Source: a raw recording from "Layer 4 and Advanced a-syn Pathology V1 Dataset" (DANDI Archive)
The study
Alpha-synuclein preformed fibrils, which seed Lewy-like aggregates, were injected into mouse primary visual cortex (V1). Neuronal calcium was then imaged in vivo, in layer 4 at 3-6 months and in another mouse line at a later stage.

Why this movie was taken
It is one of many runs, visual-stimulation or spontaneous, collected to follow neuronal activity; it was not chosen for what it shows. It is a visual stimulation run (DG, read as drifting gratings) in a live Scnn1a-Cre:GCaMP8s mouse, 5 months after injection. Whether this mouse got fibrils or was a control is not stated. Two-photon GCaMP8s, mainly in layer 4 excitatory neurons, brightens when they fire; it does not label aggregates. Left: fluorescence. Right: same field, rise above each pixel's 30th percentile in this clip, black 0% to white +116%; fine speckle is noise, embossed edges are tissue motion. The clip is a 59.6 s excerpt (raw frames 438-1037 of 1500, taken at 10 Hz), four raw frames averaged into each of 150 (0.4 s), rigidly aligned and smoothed. Contrast is fixed; bleaching is uncorrected. Scale and stimulus times are not recorded; the picture may be rotated or mirrored.

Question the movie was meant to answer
Which cells, if any, change in calcium signal during a visual stimulation run, when, and are any changes shared between cells?

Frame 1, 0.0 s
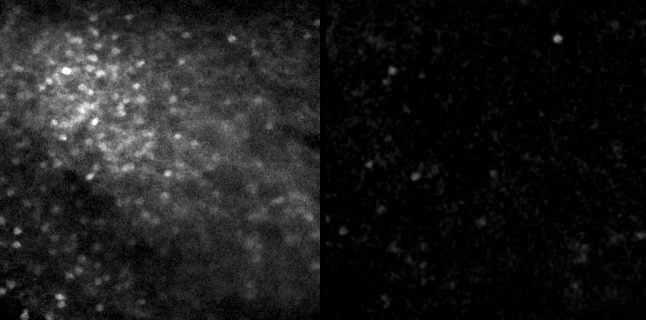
The field holds layer 4 excitatory neurons of mouse V1, the main cortical target of visual thalamic input. In healthy V1, thalamic and recurrent excitation drive these cells and local inhibition keeps their firing sparse; many prefer particular grating orientations, so a drifting grating should recruit a subset. Spikes open voltage-gated calcium channels, calcium binds GCaMP8s, and each soma brightens within a fraction of a second, then dims as calcium is cleared. In other work, fibril-seeded alpha-synuclein aggregates can disturb synapses and excitability, but this mouse's treatment is unknown and aggregates are unlabelled. The run therefore asks which neurons respond, and whether they do so together.

At this moment the population is mostly quiet. Labelled somata crowd one part of the field over a haze that probably comes from neurites and out-of-focus cells, and thin out elsewhere, perhaps because the plane cuts layer 4 obliquely or expression varies. That resting brightness reflects indicator level as well as calcium. Only scattered somata exceed their own baseline: one outlying neuron most clearly, and a few weaker ones in and around the dense cluster, while most of their neighbours stay near baseline. This looks like sparse firing, but one frame cannot separate grating responses from spontaneous activity.

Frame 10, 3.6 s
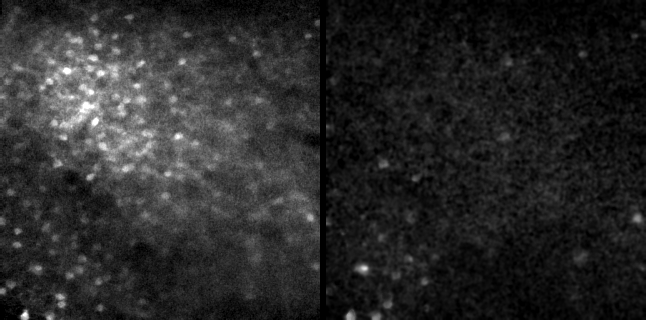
Activity passes from one sparse set of neurons to another, then a weak, widespread rise joins it. The outlying neuron that led at the start drops to near baseline within 0.8 s, while a neuron at the edge of the sparsely labelled group away from the dense cluster flares by 1.2 s. It stays strongly raised through 2.4 s and is dimming by 3.2 s, which fits a burst or sustained firing followed by calcium clearance better than a single spike.

From about 2.4 s the haze between somata also brightens, reaching most of the field by 3.2 to 3.6 s. That is probably calcium in many axons and dendrites driven by shared input, perhaps a grating or a change in arousal, although a slight focus shift could contribute. By 3.6 s another neuron in the sparse group rises sharply, with weaker rises in a few neighbours and one distant cell. This is partial co-activation; without stimulus times it cannot be called a visual response.

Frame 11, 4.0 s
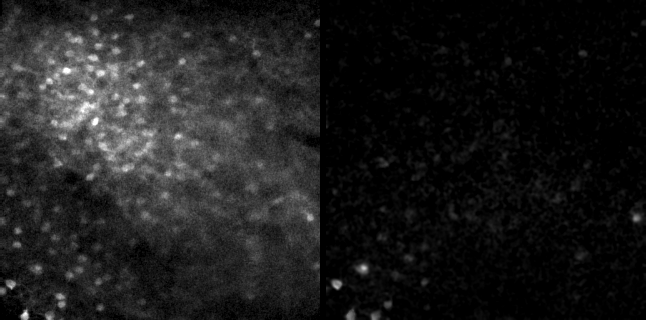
The shared rise ends, while a small set of neurons in the sparse group stays active and gains a member. Within 0.4 s the haze falls back toward baseline across almost the whole field, and the weakly raised somata at the border of the dense cluster and beyond it fade too. The neuron that rose at 3.6 s remains elevated, as do several sparse-group neighbours and the distant cell, and another neuron at the edge of the sparse group now jumps well above its baseline.

That contrast suggests local, cell-specific firing that outlasts the widespread signal, perhaps through shared tuning or recurrent excitation. The haze loses about 12% of baseline in this one step, in neurites and somata together, as expected when shared input ends and calcium clears. The pattern of somata in the dense cluster stays as sharp as before, so a focus shift is not needed to explain the drop, although a small one cannot be excluded. The active neurons' grouping remains only a hint of coordination.

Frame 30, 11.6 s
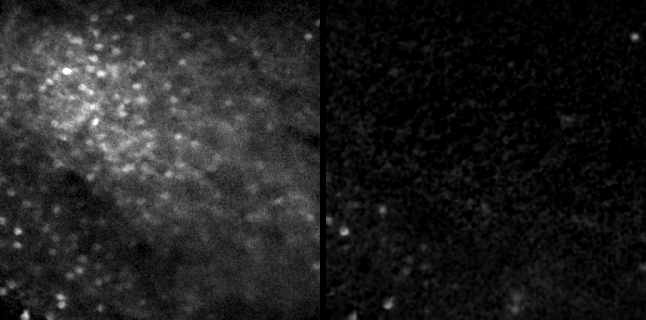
The population goes nearly silent, then different neurons take turns being active. By 5.2 s most of the sparse-group cells active at 4.0 s have returned near baseline, so their co-activation was brief. The far-edge neuron, the same cell that flared at 1.2 s, is the exception: it rises again by 5.6 s and stays raised in pulses through 10.4 s, weaker by 11.6 s. That suggests repeated firing, though motion could distort its signal at the field border. A neighbour on the same border flares for about a second near 7.6 s.

The haze returns in several short pulses, near 6.0 to 6.4 s, 7.6 s and 8.8 to 9.6 s, of similar strength and with near-baseline gaps between. Recurring shared input, perhaps successive gratings or arousal changes, would fit, but so would small focus shifts.

At 9.2 s a neuron bordering the dense cluster flares with weaker neighbours, some sparse-group cells and a distant neuron. By 11.6 s the border neuron is quiet, while the distant neuron and two sparse-group cells are raised. Participation is therefore partial and changing. Tissue motion at 11.6 s makes fainter changes unreliable.

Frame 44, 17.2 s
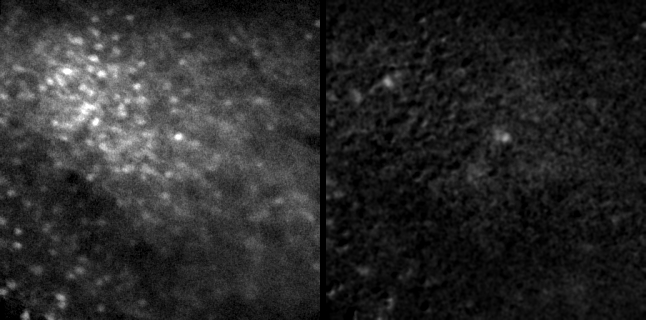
Activity moves from the sparse group to the dense cluster, where one neuron holds its calcium high for about 5 s. This neuron on the cluster's border, which flared at 9.2 s, rises sharply again by 12.0 s and stays raised through 17.2 s. GCaMP8s decays too fast for one brief burst to explain that, so the cell is probably firing repeatedly, as a neuron driven by its preferred grating or one with ongoing spontaneous activity might.

Its activity is not shared by most of the population. The distant neuron and the sparse-group pair mostly fade by 13.6 to 14.4 s, while the far-edge neuron flares again, then drops by 16.4 s, supporting repeated firing. Two cells inside the cluster, however, rise together at 14.0 s, weaken together, and rise together again at 16.4 s, when a sparse-group neuron briefly joins. Their matched onsets suggest common input to this pair, whereas the border neuron's earlier onset favours at least partly separate drive.

The haze rises at 13.2 to 14.0 s, disappears by 14.4 s and returns in pulses, out of step with the border neuron's steady signal. Motion at 17.2 s obscures weaker responses.

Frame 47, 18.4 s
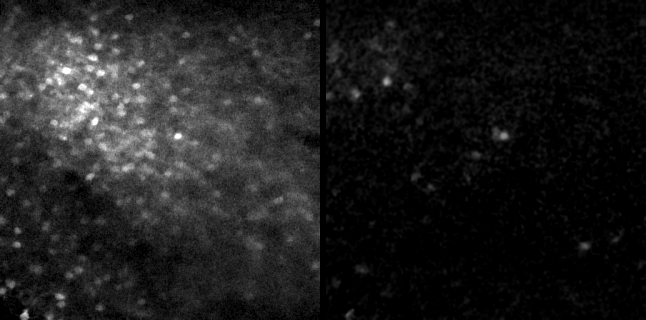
The border neuron keeps its calcium high, now for about 6 s, and two neurons inside the dense cluster stay raised with it through 18.4 s. As the tissue motion settles by 17.6 s, these signals stay in compact somata, which supports continued firing. A dimmer patch touching the border neuron also stays raised, probably a second cell or its own dendrite.

Others join more briefly. A neuron far from both groups rises at 17.6 s, is strongest at 18.0 s and is dimming by 18.4 s, as expected of a short burst. A sparse-group neuron and a few cells along the cluster's lower border are also raised at 17.6 s, then weaken.

The faint haze drops sharply by 18.4 s, when most of the tissue is at or below its baseline. Lost shared input or a small focus shift could explain this, and either would exaggerate the weaker cells' fading. The persistent somata again look driven separately from the haze, though their overlap could reflect shared tuning.

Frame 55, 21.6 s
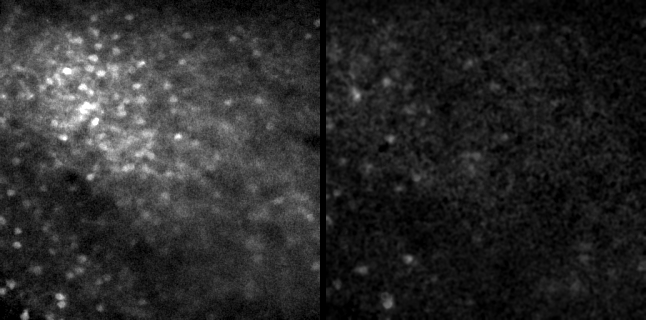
The long activity of the border neuron and the two cluster neurons weakens but does not end, while firing breaks out in neurons on opposite sides of the tissue. The border neuron loses about 40% of its rise by 19.2 s, partly recovers at 20.4 s, and is still above baseline at 21.2 s. The two cluster neurons dip most deeply near 20.0 s, then recover by 20.4 to 21.6 s. A partial fall and recovery in all three fits firing that slackens and resumes, perhaps with some shared input.

The far-edge neuron, which fired repeatedly earlier, rises strongly by 18.8 s. By 19.6 s another sparse-group neuron has joined it, along with the outlying neuron across the cluster that led at the start; that cell is dimming by 20.4 s, and the sparse pair has nearly faded by 21.2 s. A third neuron inside the cluster flares at 20.8 s. Overlapping activity in such separated cells could reflect shared tuning or coincidence.

From 21.2 to 21.6 s the haze rises by about 12%, with modest rises in cluster and sparse-group somata. The in-focus somata stay sharp, so weak shared input to neurites and cells is more likely than a focus shift, but this is not clear population recruitment.

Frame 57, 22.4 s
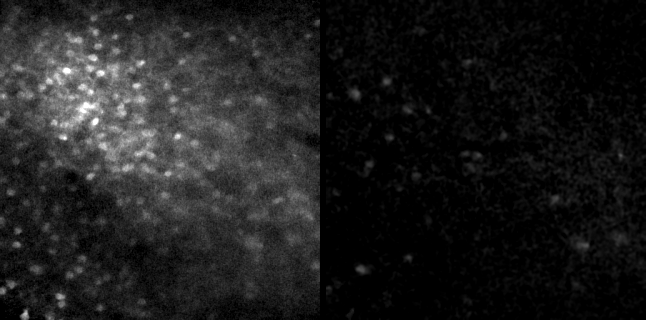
The shared background signal drops, leaving a small set of neurons still active, which strengthens the case that some of the modest rises at 21.6 s were real firing. By 22.4 s the haze has fallen to about baseline or below over the dense cluster and sparse group, yet several compact cluster somata stay weakly raised. Among them are the two cluster neurons active since 14 s, with their border companion also slightly raised, so this set has now overlapped for about 8 s. Two or three cells along the cluster's lower border become distinct too. Persistence without haze argues against focus alone and suggests overlapping activity in a subset, perhaps through shared input.

The sparse group separates at the same time. One neuron climbs by 22.0 s and is still raised at 22.4 s, while two that were active with it at 21.6 s fade, so their drive was not fully shared.

Across the tissue from both groups, two broad patches brighten by 22.4 s, probably somata slightly out of focus. Faint haze also lingers on that side; this uneven fall could be local neurite activity or a slight tilt of the tissue.

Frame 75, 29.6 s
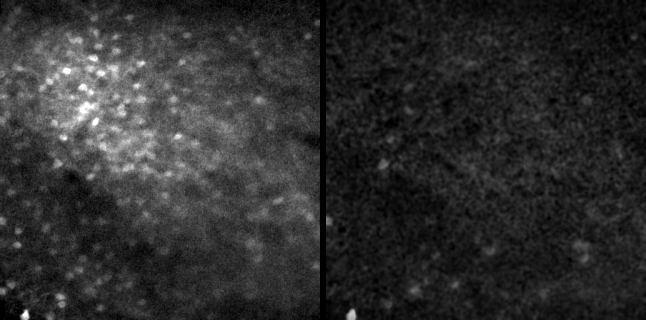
The network falls nearly silent, then a few neurons fire in succession before another widespread rise. By 23.6 s the sparse-group neuron is near baseline, and the border neuron and its two cluster companions have faded within about a second of one another, a nearly shared ending. By 24.8 s the cluster neuron that flared at 20.8 s, a cell at the near field border and a distant cell are raised together. The cluster neuron dips by 26.0 s and then lingers weakly, as when firing slackens. The far-edge neuron is raised from 24.8 s, peaks near 26.0 s, declines, and is strong again at 29.6 s. This fits its repeated firing, although its border position still allows motion to contribute.

At 28.4 s almost the whole tissue is at or below baseline, yet a neuron on the cluster's lower border is raised and stays so. By 29.6 s haze covers the field, about 16% above its usual level, and the distant broad patches become ring-like, as expected of cytoplasmic GCaMP8s around nuclei. The dense cluster's somata keep their pattern and contrast, so this rise is probably mostly calcium in many neurites and cells; a small axial shift could still sharpen the rings.

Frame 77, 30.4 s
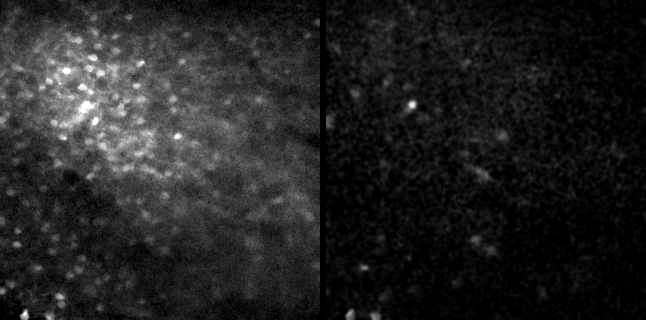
A new mix of neurons becomes active as the widespread signal peaks and ends. By 30.0 s one neuron inside the dense cluster, the cell raised at 24.8 s, has risen sharply within one 0.4 s step, and it stays high at 30.4 s. A sparse-group cell, a pair of neurons beyond the cluster and an elongated patch on the cluster's edge, possibly a soma with its dendrite, are also raised by 30.0 s and persist. The border neuron of the earlier long episode rises weakly again with one of its two cluster companions at 30.0 s, and the other follows by 30.4 s, so that set recurs. A second cell beside the far-edge neuron joins too. The lower-border neuron fades instead, consistent with its firing ending.

The haze reaches about 20% above its usual level at 30.0 s and drops across most of the tissue only by 30.4 s, after the cluster neuron's rise, so that rise is probably real firing. The distant ring-like patches have mostly faded already, through brief firing or a slight local shift. Near-simultaneous onsets in separated cells suggest a shared drive, perhaps a grating, though the haze makes the weaker rises at 30.0 s less certain.

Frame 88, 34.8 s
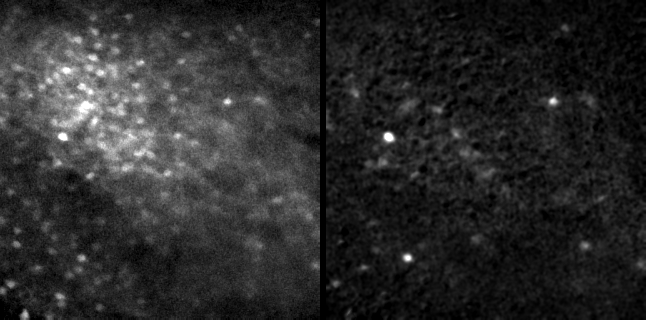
The active set turns over again: the group active at 30.4 s falls quiet, then a few widely separated neurons enter overlapping, sustained activity. By 31.2 s the second cell beside the far-edge neuron and the elongated patch are near baseline and the pair beyond the cluster is fading; the cluster neuron dims more gradually, as after a burst. The far-edge neuron pulses through 34.0 s and is much weaker at 34.8 s.

By 32.0 s a sparse-group neuron is strongly raised, a lone neuron across the cluster is raised, and the lower-border neuron active at 28.4 s flares again, then weakens. Near it, on a different stretch of the cluster's edge from the border neuron of 12 to 22 s, another border neuron joins by 32.8 s and climbs through 34.0 s, probably because repeated firing adds calcium faster than it is cleared. A cell inside the cluster rises with it at 32.8 s.

These four neurons remain raised at 34.8 s. They were already active at 33.2 s with almost no haze, which argues against a focus shift. Shared grating preference could explain their overlap, but the staggered onsets also allow separate drives. Haze returns from 33.6 s, and motion at 34.8 s makes weaker cluster signals unreliable.

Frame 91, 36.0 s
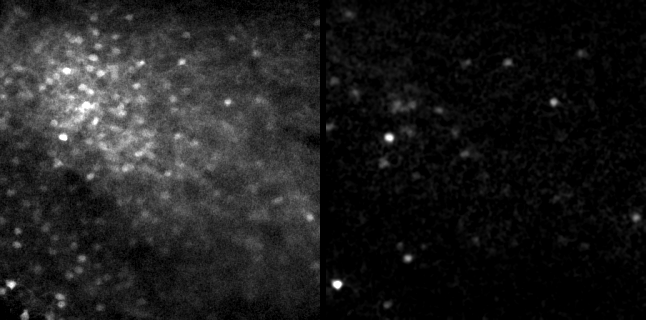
Firing begins to pass from part of the sustained set to new, scattered cells. The cluster-border neuron keeps its calcium high, now for over 3 s, which suggests continued firing. Its sparse-group partner weakens from 35.2 s, its cluster companion is fading too, and the lone neuron dims by 36.0 s without returning to baseline, so their activity slackens at different times, favouring at least partly separate drives.

Another neuron near the sparse group's outer edge, briefly active at 4.0 and 20 s, climbs over successive frames from 34.8 s and is among the brightest by 36.0 s, as when repeated spikes add calcium faster than it is cleared. A cell beyond the cluster and one at the opposite field border are also raised by 35.6 s and persist. These near-simultaneous onsets could reflect shared tuning or coincidence.

With the motion settled, several weak cluster signals from 34.8 s remain in place even as the haze falls sharply by 36.0 s. Some were therefore probably real, low-level firing, although neurites may contribute to the more diffuse patches.

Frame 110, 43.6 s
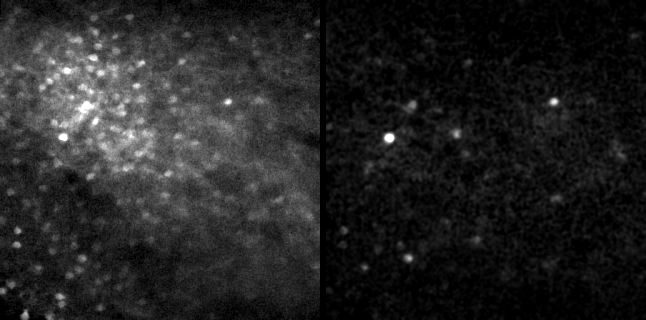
The border neuron and the lone neuron lose much of their calcium and then rise again, and the set of 33 s reassembles around them, so they probably received renewed drive. Both stay above baseline in every frame. The lone cell recovers in separate pulses near 37.6 and 39.6 s, then dims to a low at 42.0 s; the border cell declines more steadily, to a low at 41.6 s. Within about a second from 42.4 s both climb, the sparse-group partner rises, and the cluster cell that joined them at 32.8 s returns, and by 43.6 s all four are well raised. This recurrence strengthens the case for shared tuning or input, though the unequal pulses between still imply partly separate drives.

The outer-edge neuron dims sharply after 36.0 s but pulses again near 37.2 and 40.0 s. The far-edge neuron is raised from 37.2 to 39.6 s, weakens at 40.0 s, is strong again at 41.6 to 42.4 s and is quiet by 43.2 to 43.6 s, extending its repeated firing. Another cluster neuron, the one raised at 24.8 and 30.4 s, is active at 40.8 s, when haze is absent, which favours real firing. The weak haze comes and goes without matching these cells, so it cannot alone explain them.

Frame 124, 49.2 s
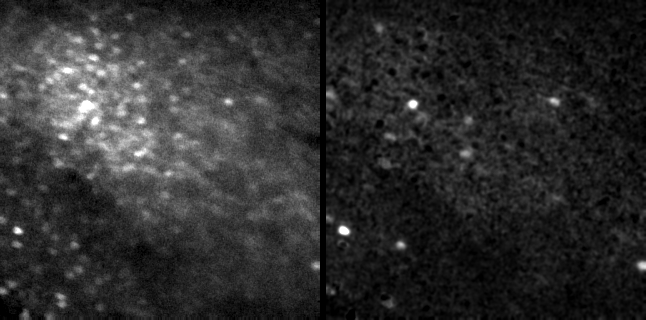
The cluster-border neuron and the lone neuron stay active together for nearly 5 s while the rest of the network turns over around them. Their sparse-group partner fades by 44.4 s. At 45.6 s most other somata and the haze are near baseline, so this pair's calcium reflects cell-specific, probably repeated firing. Their declines differ, though: the border neuron dims from 47.2 s, while the lone cell is still strong at 48.4 s. That again fits overlapping tuning with partly separate drives.

The far-edge neuron joins strongly at 45.6 to 46.4 s and is quiet by 48.4 s, another of its repeated bursts. Activity then spreads within the dense cluster: one neuron rises by 47.2 s, and two more by 48.4 s with a sparse-group cell. One of those two, weakly active at 43.6 s, is intense by 49.2 s while its neighbour fades.

Another sparse-group neuron and a cell at the opposite field border flare by 49.2 s. Tissue motion then makes the border cell's rise and the lone cell's dimming less certain.

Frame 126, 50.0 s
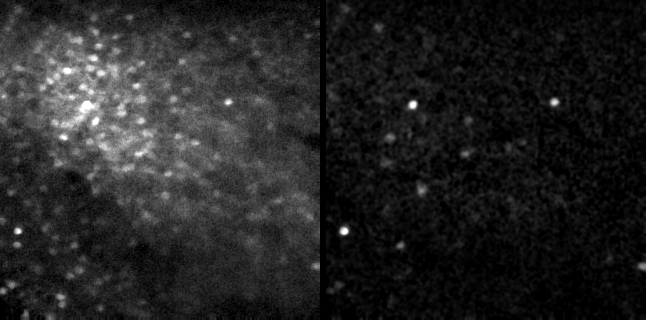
The activity that spread at 49.2 s narrows to a few neurons that keep firing. With the motion settled and the haze falling toward baseline, the intense cluster neuron, the lone neuron and the bright sparse-group cell all remain compact and strongly raised through 50.0 s. Their signals therefore probably reflect cytoplasmic calcium held up by repeated spikes, not displaced tissue. The lone cell's apparent dimming at 49.2 s was probably mostly motion, since it is bright again by 49.6 s; its long activity has not ended.

The second sparse-group cell fades over both steps and the opposite-border neuron weakens by 50.0 s, as after shorter bursts, although the latter's position still leaves motion possible. Several cluster cells stay weakly raised. One cell just outside the cluster's lower edge rises only at 50.0 s, and its angular outline may include a proximal dendrite. Overlapping activity with unequal endings again suggests partly shared drive at most.

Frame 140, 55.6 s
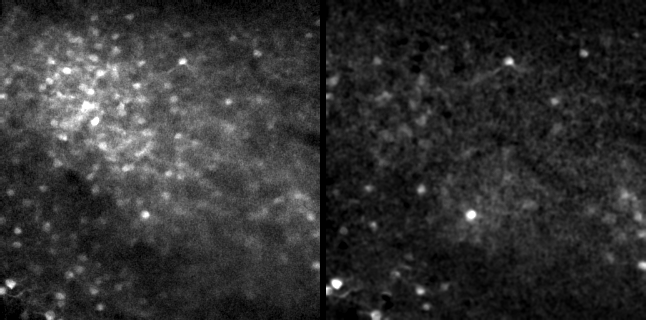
The long-lasting activity of the lone neuron winds down while two neurons at opposite field borders hold their calcium high. The intense cluster neuron is much weaker by 50.8 s; the lone cell and the bright sparse-group cell fade more slowly, mostly after 52.0 s, as expected when sustained firing slackens. The sparse group's outer-edge neuron, last active at 40.0 s, is strongly raised from 50.4 s through 55.6 s, probably by repeated firing, while the far-edge neuron stays quiet. The opposite-border cell recovers too, so its weakening at 50.0 s was not the end of its activity. The cell just outside the cluster's lower edge that rose at 50.0 s also stays raised throughout. Two neurons beyond the cluster flare together briefly near 52.0 s, one of them the outlying neuron active at 0 and 20 s, and another sparse-group cell joins by 53.2 to 53.6 s.

By 55.6 s two widely separated neurons rise sharply, one with thin, probably dendritic processes and active earlier at 35.6 s. Haze increases and some cluster spots darken, so a small focus shift may contribute, but both somata were faintly visible before and the rises are compact, so real firing, perhaps with dendritic calcium entry, is the likelier main cause.

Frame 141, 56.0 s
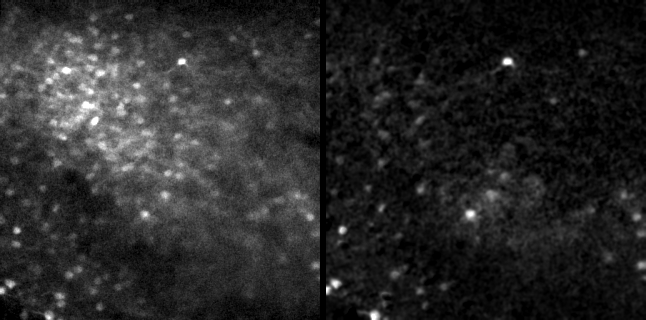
The two neurons that rose at 55.6 s now separate, and activity appears beside one of them. The cell with thin processes is even brighter as the haze falls across most of the tissue, so the haze cannot explain its rise and continued firing is likely. Its processes fade, either because thin dendrites clear calcium faster than the soma or because they have slipped out of focus. The other cell stays strongly raised but dims slightly, as when firing slackens.

Next to that dimming cell, a neighbour becomes distinct within this single step, with weaker, more diffuse patches around it, while haze elsewhere drops. Local recurrent or shared input to somata and neurites could do this, but a slight tilt or focus shift could too.

In the sparse group, one neuron brightens while two others fade and the cells at the field edge stay raised, so turnover there continues without a common onset or ending.

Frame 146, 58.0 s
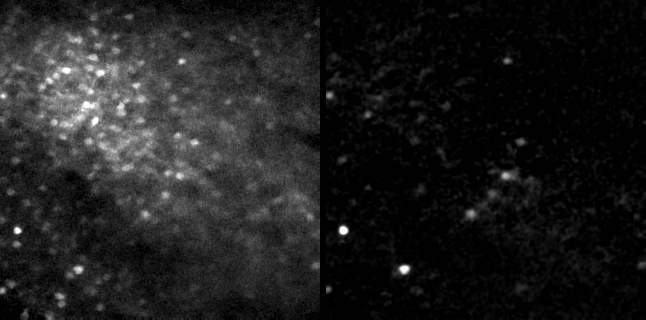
Firing in the separated pair winds down while two sparse-group neurons become the most active cells in the field. The cell that showed thin processes dims gradually from 56.4 s, to a little over a third of its peak rise by 58.0 s. The other member of the pair drops sharply by 56.4 s, then lingers well above baseline. These unequal declines suggest that their shared onset did not bring equally sustained firing.

In the sparse group, one neuron stays strongly raised throughout, probably through repeated spikes, while a second jumps by 57.6 s and remains intense at 58.0 s. The outer-edge neuron falls quiet by 57.2 s, after more than 6 s of raised calcium, and the opposite-border cell fades more slowly.

Motion at 57.6 s blurs weak cluster signals, but the haze then drops to or below baseline. Beside the dimming pair member, one neighbour is compact and raised at 58.0 s and fainter patches persist, favouring local neuronal or neurite activity over the tilt considered earlier. One small cluster neuron, raised since 56.8 s, also persists weakly.

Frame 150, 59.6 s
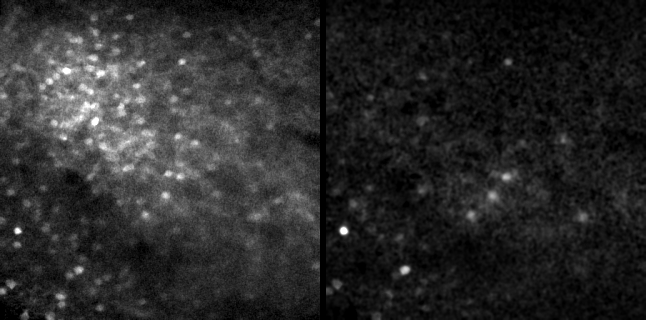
The movie ends with a few neurons still firing as another widespread rise begins. At 58.4 to 58.8 s almost all the tissue is at or below baseline, yet a row of three neurons just beyond the dense cluster stays weakly raised. This supports real local activity in the group noted beside the dimming pair member. Of the two intense sparse-group neurons, one stays strongly raised throughout, probably by repeated spikes, while the other dims gradually, so their drives differ at least in part.

Haze returns from 59.2 s, the middle cell of the row brightens more than its neighbours, two more distant somata emerge, and the outer-edge neuron starts to rise again. The dense cluster's somata stay sharp and do not darken, so new firing and shared neurite activity are more likely than a focus shift, although two frames cannot exclude a small one.

Across the clip, individual neurons show repeated or sustained activity in small, changing, partly overlapping sets, a few of which recur. Without stimulus times, grating responses cannot be separated from spontaneous firing, nor can any effect of alpha-synuclein be judged.

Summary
Layer 4 excitatory neurons in V1 integrate thalamic and recurrent input; spikes admit calcium, which GCaMP8s reports until it is cleared. Throughout the clip, activity stayed sparse and moved between small, changing sets of neurons. Some flared for about a second, while others held calcium high for many seconds, probably by repeated firing. A neuron on the dense cluster's border was raised from 12.0 to about 22.4 s, joined from 14.0 s by two cells inside the cluster. A different border neuron was active from 32.8 s and again from about 42.4 s, and a lone neuron across the cluster stayed above baseline from 31.6 to about 55 s. The sparse group's far-edge neuron fired in repeated pulses from 1.2 to 47.6 s and then stopped; a separate outer-edge neuron was strongly raised from 50.4 to 55.6 s. One cluster neuron was raised near 24.8, 30.4, 40.8 and 50.0 s, so the same cells were recruited more than once. At 58 to 59.6 s, sparse-group neurons and a row of three just beyond the cluster were active. Widespread haze came and went within a second or two, peaking about 20% above its usual level at 30.0 s. Somata usually stayed sharp as it rose, which favours shared neurite activity over focus shifts as the main cause.

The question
Partly answered. Individual neurons clearly change calcium: compact somata rise well above baseline while most neighbours do not, as at 18.4, 30.4, 50.0 and 59.6 s. Sharing is limited but real in small sets. The later border neuron, the lone neuron, a sparse-group neuron and a cluster cell overlapped at 33 to 36 s, including when haze was nearly absent, and rose again within about a second of one another near 43 s; their traces correlate at about 0.5 to 0.8. The earlier border neuron and its two cluster companions overlapped from 14 to 22 s and rose weakly again at 30.0 to 30.4 s. Members still differ in some onsets and endings. The only near-global rises are the haze. Haze of similar size also occurs in a spontaneous run from the same mouse in another field, so it need not be driven by gratings; in other work, V1 neuropil signals are coherent over at least 200 µm even when independent of the stimulus (PMC5519560). The movie cannot say whether gratings caused any of this, because stimulus times are missing, nor whether alpha-synuclein matters, because treatment is unknown and aggregates are unlabelled.

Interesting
1. Four separated neurons, the later border and lone cells with a sparse-group and a cluster neuron, were active together at 33 to 36 s and again at 43 to 44 s. They could share orientation tuning or input. Confidence is moderate that they covary and low as to why, with only two main overlaps and a set picked after seeing it. Test: compare tuning, and trial-shuffled and spontaneous correlations, across the full run.

2. Some neurons hold calcium high for 5 s or more, and the lone neuron stays raised for over 20 s. This could be a sustained response, ongoing spontaneous firing or abnormal excitability. In other work, fibril seeding raised activity in layer 2/3 of somatosensory cortex after nine months (PMC8643497), but nothing here shows that this mouse is affected. I am fairly sure of the prolonged signal, unsure of its cause. Test: align to stimulus times, record spikes from such cells, and compare fibril and control mice.

3. A few cluster somata look bright in every frame yet rarely exceed their own baseline. They may express more indicator, be unhealthy, or fire so steadily that the baseline hides it. Persistent brightness is clear; its meaning is a guess. Test: targeted electrophysiology, a calcium-independent red label, and later histology for nuclear GCaMP and phosphorylated alpha-synuclein.

